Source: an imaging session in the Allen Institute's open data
# A visual cortex that beat four times a second until the mouse ran

For the first six minutes of this recording a mouse sat still, and the upper layers of its primary visual cortex pulsed together about four times a second. A grating appearing on the screen briefly pushed these neurons down, restarted their rhythm and quickened it. At first a strong grating also raised their mean activity, but by the end of the rest it lowered it. Then the mouse began to run, the rhythm stopped, and the same gratings produced a steady rise. Later, whenever the animal paused between runs, a strong grating again lowered the mean activity of the population.

One circuit thus answered one stimulus in opposite ways within a quarter of an hour. Throughout, its neurons kept reporting which way the grating moved. What changed was how strongly and how soon they did so.

## The circuit and the experiment

Primary visual cortex receives the eye's signals through the thalamus, mainly in layer 4, and passes them up to layers 2 and 3. There, excitatory neurons selective for orientation and direction are held in check by several kinds of inhibitory neuron. Above them, layer 1 holds a sparse population of almost purely inhibitory cells. Arousal and locomotion are known to change how this whole circuit responds.

The mouse, a six-month-old male head-fixed above a running wheel, carried the fast calcium indicator jGCaMP8s in both excitatory and inhibitory neurons, tethered so that it stays mostly in cell bodies. Two-photon imaging followed 3,180 neurons in eight planes of a column 400 µm wide, from 38 to 315 µm deep. This spans layer 1, layers 2 and 3, and perhaps the top of layer 4. Each cell was sampled 9.5 times a second, but the planes were visited in staggered pairs, so activity shared by the column can be followed 38 times a second. Activity is given as ΔF/F, the percentage change in fluorescence from a cell's baseline.

There was no task. Gratings drifted at one cycle per second in eight directions, each lasting two seconds and followed by one second of grey. Of 255 trials, 120 were strong (80% contrast), 120 were faint (10%) and 15 stayed grey. The animal's behaviour divided them into the opening **long rest** (115 trials), **running** at a median 38 cm/s (103), and **pauses** between runs (30). Seven were transitional.

The standard properties were present. Responses depended on the direction of strong gratings in 79% of neurons and of faint gratings in 45%. Horizontal motion was favoured, being preferred by 38% of the cells tuned to strong gratings against 25% expected from an even spread.

## The resting column shares a rhythm that vision resets

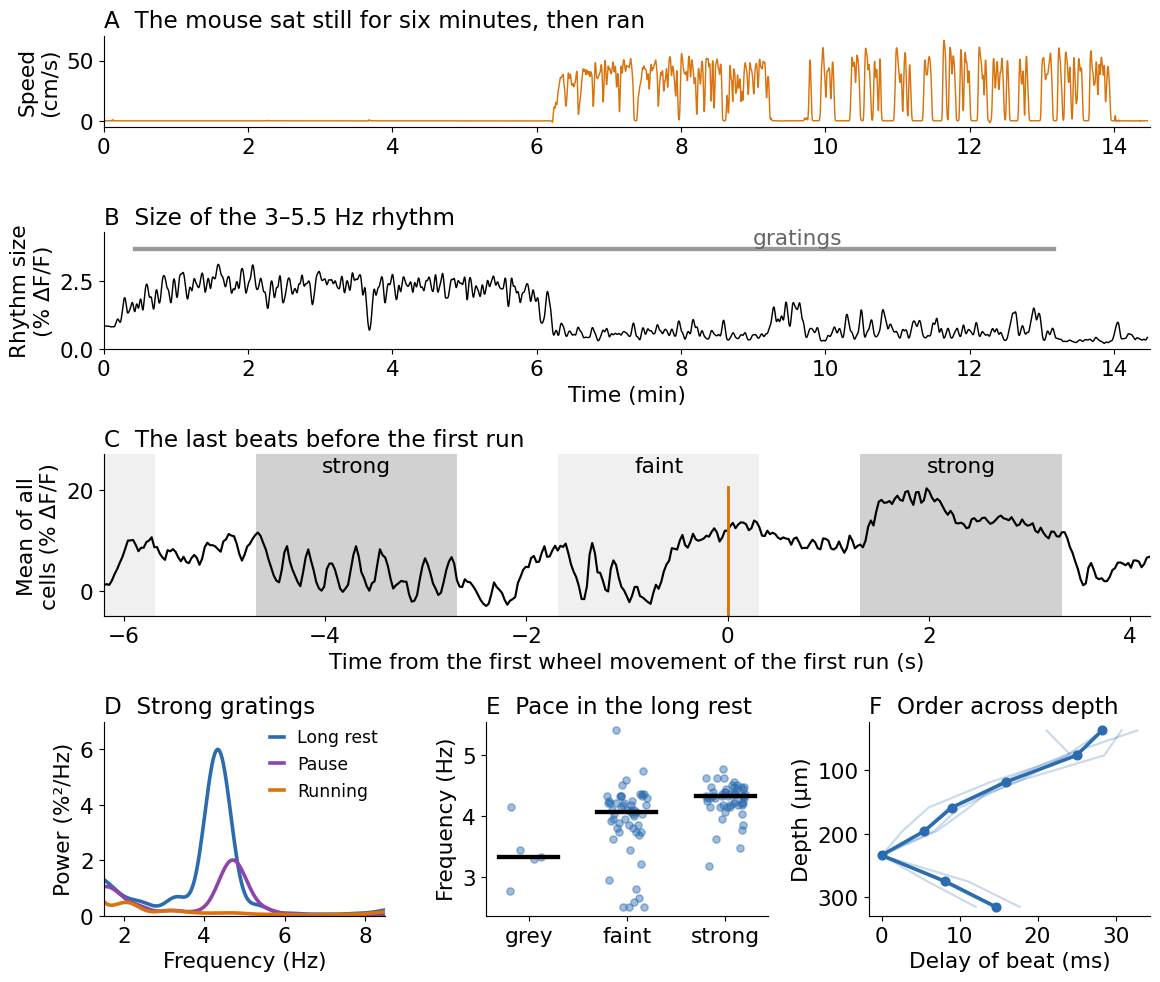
During the long rest, the population's fluctuation at 3–5.5 Hz measured 2.4% ΔF/F (root mean square) during strong gratings. During running it measured 0.4%, with no distinct peak (panels A, B and D). Participation was broad. In 93% of neurons, activity rose and fell with cells in another plane more than chance allows, and none moved significantly against them. Each cell's coupling was loose, with a median correlation of 0.23, so the rhythm is much plainer in the crowd than in any one neuron.

Slower, less regular waves, near 2.6 Hz, were already running before the first grating appeared. But the gratings set the pace (panel E). The median frequency was 3.3 Hz on the five grey trials of the long rest, 4.1 Hz during faint gratings and 4.3 Hz during strong ones. Under strong gratings it was very regular, with half of all trials between 4.2 and 4.4 Hz.

Gratings also set its timing. A strong grating drove the population to a trough at 0.21 s, followed by peaks at 0.32, 0.53, 0.75 and 0.98 s. The agreement of phase across trials, on a scale from 0 to 1, rose from 0.17 before onset to 0.73 at the first peak, and stayed above chance for about 1.4 s.

Breathing or brain movement can make images pulse, but they explain this rhythm poorly. Movement should brighten some cells and dim others, and the beats were unrelated to small movements of the wheel. Stray light from surrounding tissue contributes something: with that background subtracted in full, 72% of cells still followed the rhythm. The best evidence is that the beat depended on what each cell was seeing. Neurons shown their preferred direction swung by 14% ΔF/F in each cycle, while neurons preferring the orthogonal orientation swung by 5%. The background around the two groups swung almost equally.

Other work has described 3–5 Hz oscillations in the membrane potential of mouse visual cortex, which reduce visual responses (Einstein et al., 2017). They have been tied to the loop between thalamus and cortex (Nestvogel and McCormick, 2022), although their origin is debated. This is probably the same rhythm. A plausible mechanism is that the grating's onset recruits a wave of inhibition, the circuit rebounds from it, and stronger input shortens each recovery. Familiar stimuli evoke such oscillations more readily (Gao et al., 2021), but this session cannot say whether experience played a part.

## Each beat appears first in the depth of layer 2/3

The column did not pulse all at once (panel F). Neurons at 234 µm led. Those at 159 µm followed by 9 ms, those at 119 µm by 16 ms, and the layer 1 cells by about 28 ms. The two deepest planes also trailed, by about 8 and 15 ms. The same plane led in each quarter of the long rest (pale lines).

The 16 ms delay is the most secure, because those two depths were imaged at the same instant. The others depend on the timing of the scan. The leading depth was also the most visually tuned: 90% of its cells distinguished among strong gratings, against 56% at 77 µm and 71% at 315 µm.

This order would fit a volley that enters near the bottom of layer 2/3, within reach of thalamic and layer 4 axons, and spreads upward. That is an inference. Calcium signals that are slightly slower in superficial cells would also produce a delay, and the deep layers, where the beat might really begin, were not imaged.

## A still mouse has more than one kind of cortex

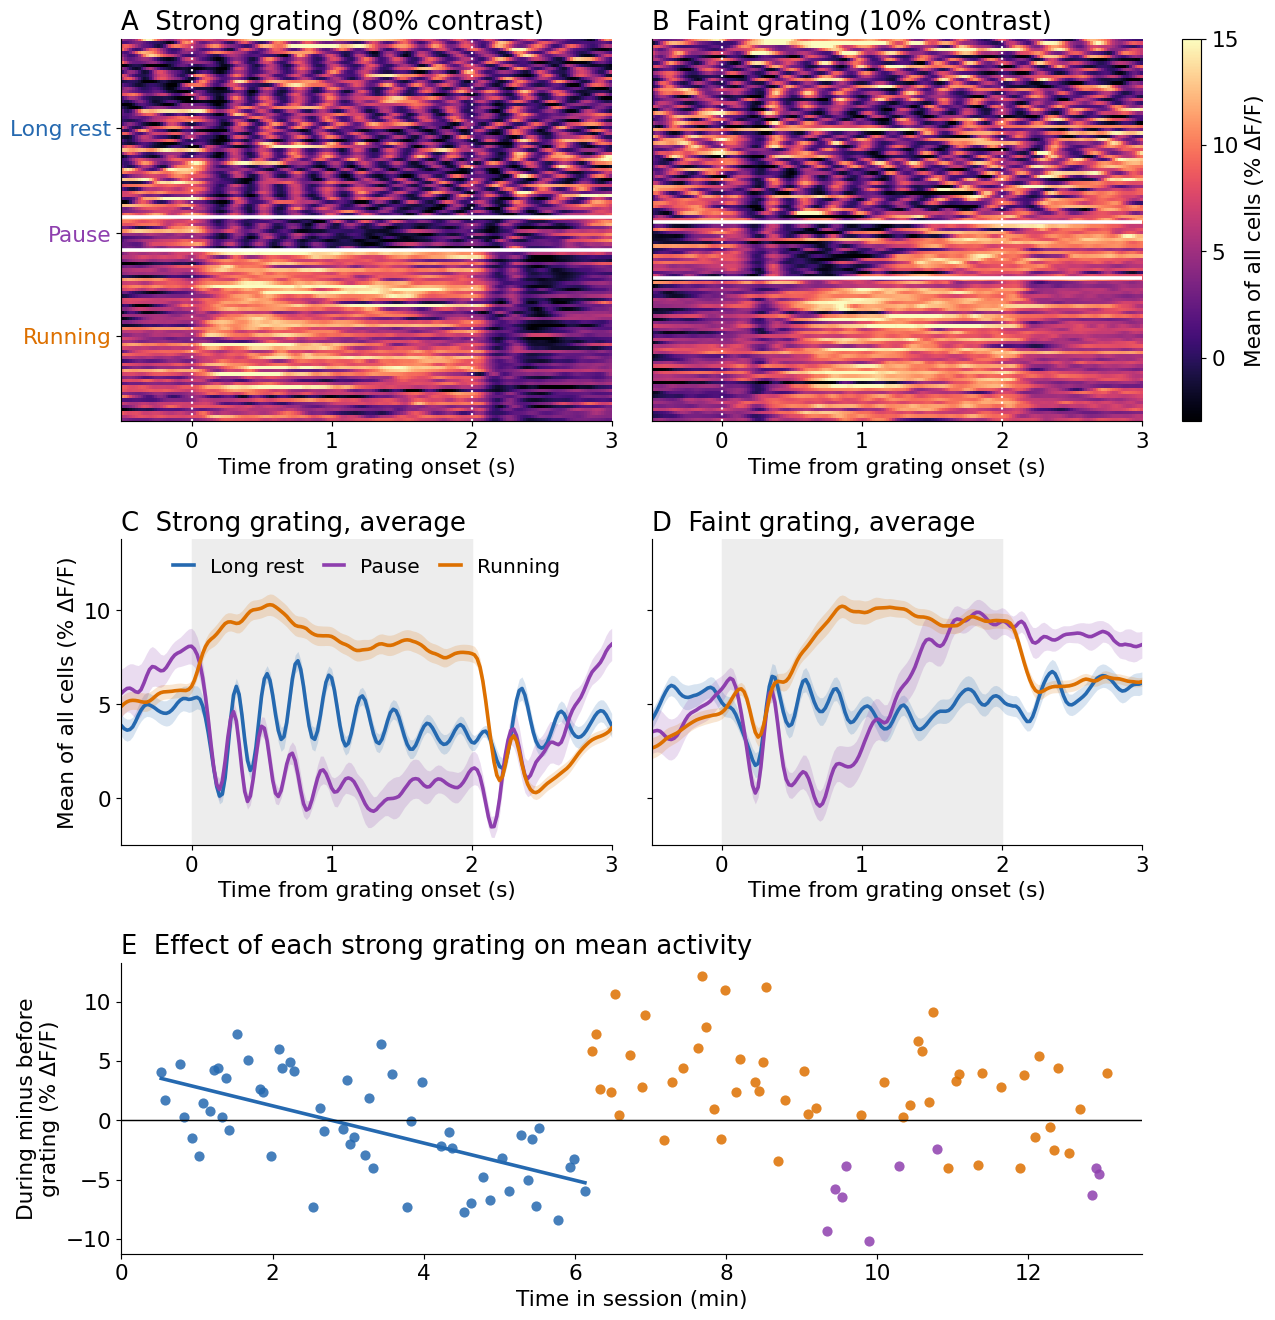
Each row in panels A and B is one trial, in order of time within each state, and the curves below are averages with their standard errors. During running, a strong grating lifted mean activity from 5.3 to 8.5% ΔF/F. Part of this was recovery from the previous grating, since activity also climbed to 6.7% on grey trials. During pauses a strong grating cut the mean from 6.7 to 1.1%, and activity fell on all ten such trials. Beats returned in the pauses, smaller and faster than before, at 4.7 Hz.

Over the long rest the mean looked nearly unchanged, at 4.6% before a strong grating and 4.0% during it, but this average conceals a reversal (panel E). In the first third of the rest, the grating raised activity from 2.8 to 4.9%. In the last third it lowered activity from 7.3 to 3.0%, with a fall on all 18 trials. The neurons had grown more active between gratings and less active during them, while their beat kept its size. The suppression seen in pauses had therefore developed before the mouse ever ran.

Time alone does not explain the gap between pauses and running. The two were interleaved, and strong gratings on running trials from the same minutes still raised activity, from 5.8 to 7.7%. The signs of these responses were also the same with no background subtraction and with full subtraction.

Faint gratings suppressed the pausing cortex only for a while. After a dip and one rebound, the population stayed about 3 points below its starting level until roughly one second had passed. It then climbed to 9%, a little above its usual level on grey, while the stimulus remained unchanged.

Stillness alone did not produce the rhythm. When the mouse sat before a grey screen just after its last run, the fluctuation was only 0.5%, against 1.5% on the grey screen that opened the session. One guess is that the mouse began drowsy, grew more alert through the rest and stayed alert in the pauses. On that reading, an alert but stationary cortex carries much ongoing activity, and a grating recruits enough inhibition to remove more than it adds. Running would tip the balance back towards excitation. No pupil measurement was available to test this, and Einstein et al. (2017) found such oscillations at both high and low arousal. Repeated exposure to the gratings could equally have changed the still cortex.

## The direction code survives the rhythm but can arrive late

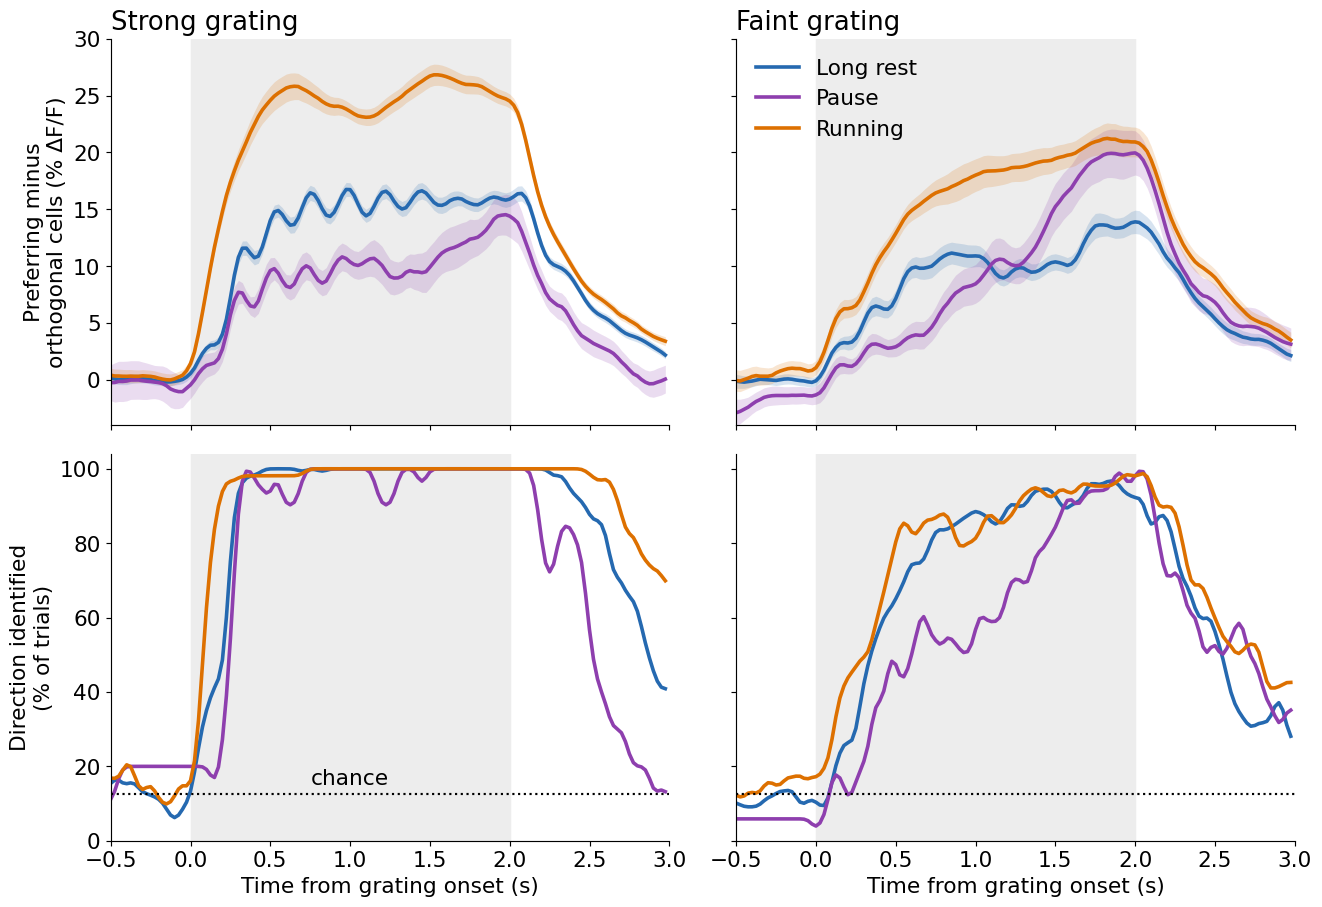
The population mean hides a selective signal, shown here as the gap between tuned neurons that prefer the current direction and those that prefer the orthogonal orientation, with preferences taken from other trials. Across all tuned cells, this gap for strong gratings was 25% ΔF/F during running, 16% during the long rest and 11% during pauses. So even while the column as a whole was suppressed, the appropriate cells were excited.

The rhythm did not scramble their message. The patterns that strong gratings evoked during running identified the direction of all 55 strong gratings in the long rest, and 53 of the 55 faint ones, where chance would give about seven. Once the response was established, a single snapshot of the population was enough to identify a strong grating (lower panels), at the troughs of the rhythm as well as its peaks. Calcium outlasts spikes, however, so the cells may still have fallen silent in each trough.

Stillness also cost time. During running, the signal for a strong grating reached half its final size in 0.17 s. At rest it started, stalled during the first trough and reached half size at 0.25 s, on the rise of the first large beat. Faint gratings took 0.3–0.4 s both during running and in the long rest, where the plateau was lower.

In pauses, faint gratings took about **one second** (95% interval 0.75–1.27 s, 17 trials). The early signal was weak but present. Between 0.5 and 1 s, snapshots matched against the patterns for strong gratings gave the right direction 52% of the time, against 79% in the long rest and 84% during running. By the last half second they reached 93%. The delay remained on the 14 trials after which the mouse stayed still, so it does not simply mark the start of another run.

The state that held back faint stimuli longest was therefore the pause, and the heavily oscillating rest did better. One guess is that onset triggers a suppression which strong input can break through, while weak input must wait for it to decay.

## Contrast changes which cells are active, most one-sidedly in layer 1

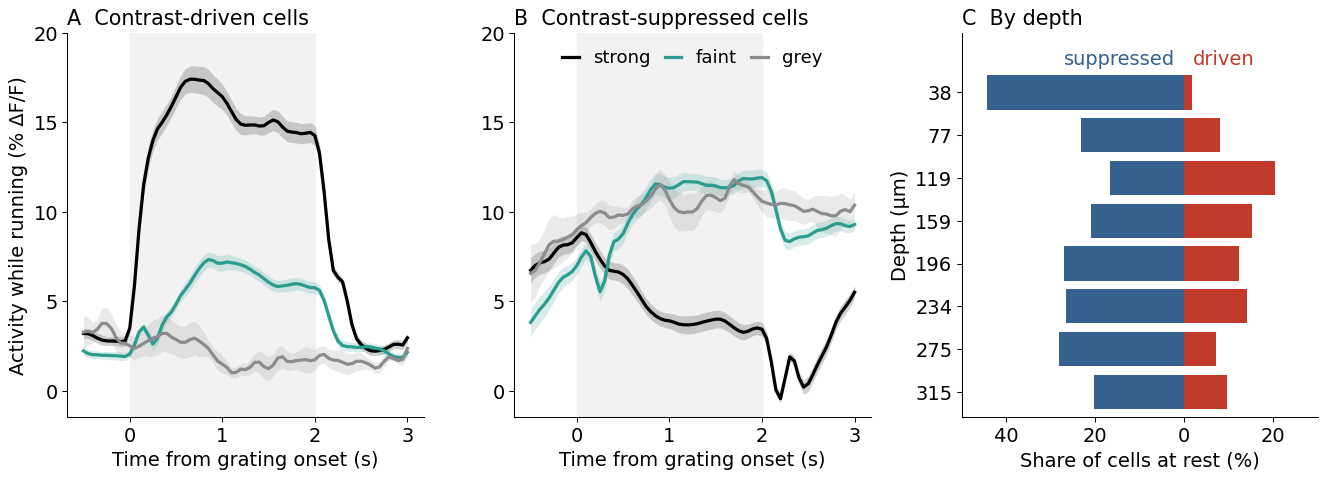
During running, strong and faint gratings produced the same mean activity, 8.5% ΔF/F, despite an eightfold difference in contrast. Opposing groups of neurons lay beneath that equality. Averaged over directions, 24% of cells were significantly more active with strong gratings and 20% with faint ones. In the long rest, the shares were 12% and 24%.

Panels A and B show the groups defined at rest as they behaved later, during running. The 395 contrast-driven cells were nearly quiet on grey, at 2% ΔF/F, and rose to 6% with faint gratings and 15% with strong ones. The 753 contrast-suppressed cells were already active on grey, at 10.6%. They averaged the same with faint gratings and fell to 4.5% with strong ones.

Much of their apparent liking for low contrast was thus ongoing activity that high contrast removed. They were not blind to faint gratings: 46% were tuned to them, and each cell's best faint direction lifted the group to 15%. Membership was also only partly fixed. During running, 315 of the 753 again significantly favoured faint gratings, while 66 switched sides. Nor did contrast rewrite the direction code, since patterns from strong gratings identified 118 of the 120 faint ones.

At rest, suppressed cells outnumbered driven ones at most depths, but layer 1 was the most lopsided (panel C). Of its 61 cells, 27 were suppressed by contrast and only one was driven. During running the count was 19 to 5. Only at 119 µm did driven cells outnumber suppressed ones in both states.

Other work suggests a mechanism. Somatostatin interneurons respond at high contrast, whereas VIP interneurons, which inhibit them, respond at low contrast and are suppressed at high contrast (Millman et al., 2020). In auditory cortex, somatostatin-expressing Martinotti cells also tightly control the sensory responses of layer 1 interneurons (Abs et al., 2018). Strong gratings probably engage this inhibition, quieting layer 1 and the neurons that are active on grey. Cell types were not identified here, and a group containing a quarter of all neurons is too large to consist of VIP cells alone.

## A strong grating leaves a hole behind it

When a strong grating vanished during running, the population collapsed. It reached a trough 0.21 s after offset, rebounded once at 0.30 s and fell again. Between 0.3 and 0.8 s after offset, activity averaged 1.4% ΔF/F, against 6.0% after faint gratings and 6.4% on grey trials. A quarter of all neurons were significantly less active than after a faint grating, and under 4% were more active. The hole was about as deep when the mouse kept running throughout.

The loss was plainest in the contrast-suppressed cells, which sat at 1.6% after a strong grating and 8.8% after a faint one. In the contrast-driven cells, lingering calcium hid it. Firing inferred from the calcium signal was about 30% lower in both groups. Fatigue is an unlikely cause, because cells that had just seen their preferred direction lost the same share as cells tuned to the orthogonal orientation. Inhibition may outlast the excitation that recruited it, or the offset may deliver a fresh pulse of inhibition. The trough and rebound have nearly the same timing as those at grating onset in the resting animal, which hints that running masks the oscillating mechanism without removing it.

When the next grating arrived, mean activity was still low, at 3.4% against 6.1%. In the long rest, too, activity at the first beat evoked by a faint grating was lower if a strong one had preceded it, at 2.7% against 6.6%. Yet the sustained direction signal, taken across rest and running, was barely touched. After a strong grating it was 96% of its size after a faint one (95% interval 91–102%), and repeating the same orientation did not weaken it. The previous stimulus mainly altered the background on which the next was drawn.

## The cortex gave little warning of running

The first run had a striking prelude, shown in panel C of the first figure. The last trough of the long rest came about 0.7 s before the wheel moved, and the population then rose to a smooth plateau. An earlier fidget had likewise interrupted the rhythm for about three seconds. It is tempting to see arousal reaching the cortex before it reaches the legs.

The rest of the session does not support a general rule. That first transition happened during a faint grating, and faint gratings later produced similar delayed rises with no run to follow. In the half second before 12 later starts, mean activity was 5.0% ΔF/F, against 4.9% at matched moments when the mouse stayed still, although so few starts could hide a rise of a point or two. Layer 1 showed no reliable lead either. Whatever signal switches this circuit between states, probably a neuromodulatory or thalamic one, left no clear mark on its mean activity ahead of movement.

## What one session can establish

These findings come from one column in one mouse, the long rest happened only once, and the pause results rest on only 27 gratings. The mechanisms proposed are untested here. The measurements do show that the mean response of this cortex to a strong grating could be positive or negative. Its sign changed with running, and also over a few minutes in which the mouse barely moved. The selective neurons conveyed direction in every case, but pooling all the still trials would have blended excitation with suppression and hidden the slow build-up of the signal for faint stimuli in pauses.

